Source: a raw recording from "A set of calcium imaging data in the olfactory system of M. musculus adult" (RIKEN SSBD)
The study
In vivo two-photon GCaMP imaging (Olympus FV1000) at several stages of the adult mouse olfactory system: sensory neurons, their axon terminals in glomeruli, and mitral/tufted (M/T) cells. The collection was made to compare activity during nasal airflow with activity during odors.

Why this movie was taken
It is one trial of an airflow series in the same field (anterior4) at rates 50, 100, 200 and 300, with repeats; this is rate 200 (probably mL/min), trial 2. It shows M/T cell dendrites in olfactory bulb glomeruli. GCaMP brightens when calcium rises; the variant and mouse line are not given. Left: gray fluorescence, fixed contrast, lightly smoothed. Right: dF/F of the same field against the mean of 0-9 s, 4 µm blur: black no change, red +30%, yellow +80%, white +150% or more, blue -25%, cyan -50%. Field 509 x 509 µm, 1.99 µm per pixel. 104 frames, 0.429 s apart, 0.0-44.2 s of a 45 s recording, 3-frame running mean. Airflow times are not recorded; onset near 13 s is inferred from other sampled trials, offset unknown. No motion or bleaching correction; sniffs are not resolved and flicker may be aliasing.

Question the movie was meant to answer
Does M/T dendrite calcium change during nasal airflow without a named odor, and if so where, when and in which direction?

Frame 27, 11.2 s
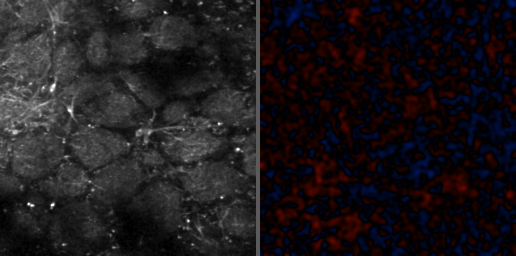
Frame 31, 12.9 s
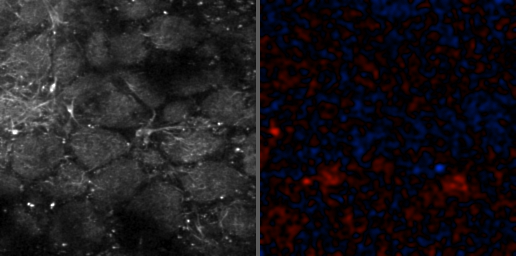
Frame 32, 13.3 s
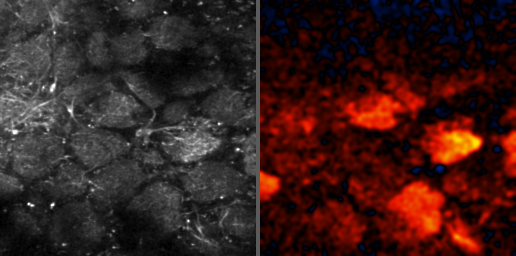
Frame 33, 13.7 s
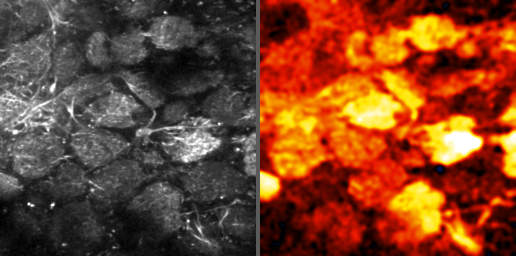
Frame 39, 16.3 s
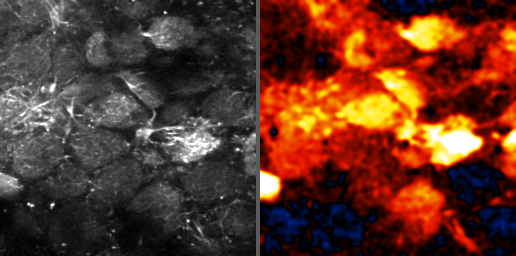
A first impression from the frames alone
Glomeruli with resting bouts are the ones airflow pushes below baseline, and they are active again afterwards. Seen: weak pre-flow rises occur at 7.3-8.6 s in or near both lower-edge glomeruli and in the narrow glomerulus above the fibre-rich region. They occur at 12.4-12.9 s in the fibre-streaked glomerulus and the one beside the strongest responder. The same outlines sit below baseline during the sustained phase and rise again later. The narrow one, which the notes did not link to this set, has its dip where its 8.6 s bout was and rises weakly at 29.6-30.0 s. Inference: airflow may switch the bulb from a spontaneously active set to a driven set, and the first set returns at offset. The dip could then be silencing of ongoing activity rather than a separate inhibitory response. A counterexample is the large glomerulus, which had a bout at 5.6 s but was strongly excited.

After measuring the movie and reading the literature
Resting flicker does not predict the airflow dip
In one patch of mouse olfactory bulb, the spots that darken during nasal airflow are mainly those the air drives weakly, and how much a spot flickers beforehand adds little; two neighbouring spots brighten strongly once the air stops.

The reader saw weak activity before airflow in five glomeruli, saw them darken during flow and brighten later, and proposed that air switches the bulb from a resting set to a driven set.

Two limits first. Everything is one field in one mouse, with no trial without airflow, and the test that separates restlessness from weak drive rests on ten glomeruli, too few to exclude a moderate link (bootstrap range -0.74 to 0.69).

What is seen: bouts of 5-10% stand above noise in 5 of 5 listed glomeruli, though the lower-edge pair is not in step. All five lie below baseline during flow; four of five are raised afterwards, the narrow one not. Across six trials the dip repeats in 4 to 6 of 6 per glomerulus.

The selection rule is weaker. The lower-right glomerulus dips in 6 of 6 trials while quiet beforehand; the small central one is highly restless yet excited here. Across 25 glomeruli, restlessness in other trials modestly predicts the dip (rho -0.34 to -0.45). With onset response held constant the link is near zero in five trials and -0.27 in the named one; among ten calm glomeruli it is 0.02. The simplest account is that weakly driven glomeruli dip and restless ones tend to be weakly driven. Weak drive might also be part of the cause; the data do not decide.

The switch fares poorly. At rates 50-100, with little sustained excitation, 15-22 of 25 glomeruli still lie below baseline after background subtraction, so the dip does not mark a special set. The five are not correlated as a unit, and restlessness does not predict later mean (rho 0.03).

The later rise is mostly the lower-edge pair: its maximum is over twice the largest resting bout in 11 of 12 glomerulus-trials, against 2 of 18 for the other three. At rates 200-300 the two rise together (0.49-0.74), but at lower rates they do not (0.07-0.24). This looks like an offset response, although offset time is not recorded.

Damping of ongoing fluctuation is the remaining support for silencing. It holds for the ten calm glomeruli as a group in 4-6 of 6 trials depending on analysis, but not for the listed five (2-4 of 6), and sniff aliasing could contribute.

Clean-air suppression of M/T cells that depends on resting activity is reported in PMC6597857, and airflow reshaping spontaneous activity in PMC3027679. The likely source paper could not be read. Circuit mechanism is inferred throughout.

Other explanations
1. Reversible switch between a resting and a driven set: about 10%.
FOR: restlessness before predicts restlessness after (rho 0.48, p 0.001); calm glomeruli as a group fluctuate less during flow (below).
AGAINST: at rates 50-100 sustained excitation nearly vanishes, yet 17, 19 and 22 of 25 glomeruli lie below baseline (15, 19, 22 after subtracting a dark-area trace). Restlessness does not predict post-flow mean (rho 0.03, p 0.79). The five listed glomeruli are not a unit: mean pairwise pre-flow correlation -0.20 to +0.23.

2. Silencing of ongoing activity: about 25%, weak.
FOR: for the 10 calm glomeruli, fluctuation falls from 1.82% before to 1.28% during and 1.73% after, lower than both in 6 of 6 trials (quadratic detrend, reference window). For B, I, O, Y a first analysis gave 6 of 6 (p 0.031).
AGAINST: on re-test with window-mean normalisation B, I, O, Y was below post-flow in only 4-6 of 6 trials depending on detrending and window, and below every other window in 3 of 6; only 17 of 24 glomerulus-trials. Per calm glomerulus: I 6, V 6, A 5, X 5, Y 5, but B 3, O 3, T 3, R 2, J 2 of 6. The listed set T, U, O, R, B is quieter than before flow in only 2-4 of 6.

3. Baseline arithmetic: about 5% alone. The link weakens from -0.45 to -0.34 with a low-percentile F0; T's sustained mean is below its pre-flow minimum in 5 of 6 trials.

4. Motion, focus, bleaching, background: about 5% for the main pattern. R at rate 50 drops 34% and never recovers, so it is drift or a state change. Dark areas gain 2-28% at rates 200-300, which would mask dips, but dim in 5 of 6 measurements at rates 50-100 (by 2-18%). Subtracting them leaves the dips.

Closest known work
PMC6597857 (opened, passages), nearest. Same: M/T GCaMP suppression by inhaling clean air alone (21 of 231 superficial tufted and 2 of 89 mitral cells); detecting suppression depends on baseline activity, which varies within a trial. Differs: single cells and single inhalations at 0.25 Hz. Left as new here: only a glomerulus-level description over six sustained-airflow trials, and the offset rise in one pair.

PMC3027679 (opened, passages). Same: deodorised nasal airflow alone changes spontaneous M/T activity. Differs: rat, units and LFP; no glomerular map.

PMC7378796 (opened, passages). Same: baseline sniff-locked M/T calcium. Differs: no sustained suppression tied to resting bouts in the passages read.

PMC4219419 (opened; the searched words had no match). Same: M/T two-photon imaging. Differs: odors.

Not opened, search result only: PMC4254087 (asynchronous spontaneous mitral bursts, rat); PMC11908152 (inter-glomerular normalisation, odors).

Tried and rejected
Came out against my own first reading: quieting in B, I, O, Y (6 of 6) is not stable to normalisation, detrending or window (4-6 of 6), and is not special to the restless ones: the other six calm glomeruli are below pre- and post-flow in 5-6 of 6 trials. It is demoted.

Other checks: shot noise (removed by covariance of interleaved halves), brightness and position (do not explain the link), dark-area subtraction (dips persist). Drift correction using half the late level leaves rho -0.37 over all 25 (p 0.02) and 0.02 among calm ones, but deepens dips where a rebound exists. The first metrics script failed on syntax and was rerun as a check.

Averaging and display: the 3-frame running mean smooths bouts and lowers independent samples but cannot create a dip lasting 6 s or a post-flow rise; measures use gray, not the colour map. Linearising gamma and the unsubtracted offset affect percentages, not signs. Fixed contrast saturates about 0.1% of pixels. Sniff aliasing could feed the fast fluctuations, including the quieting; untestable here. Outlines were placed by eye.

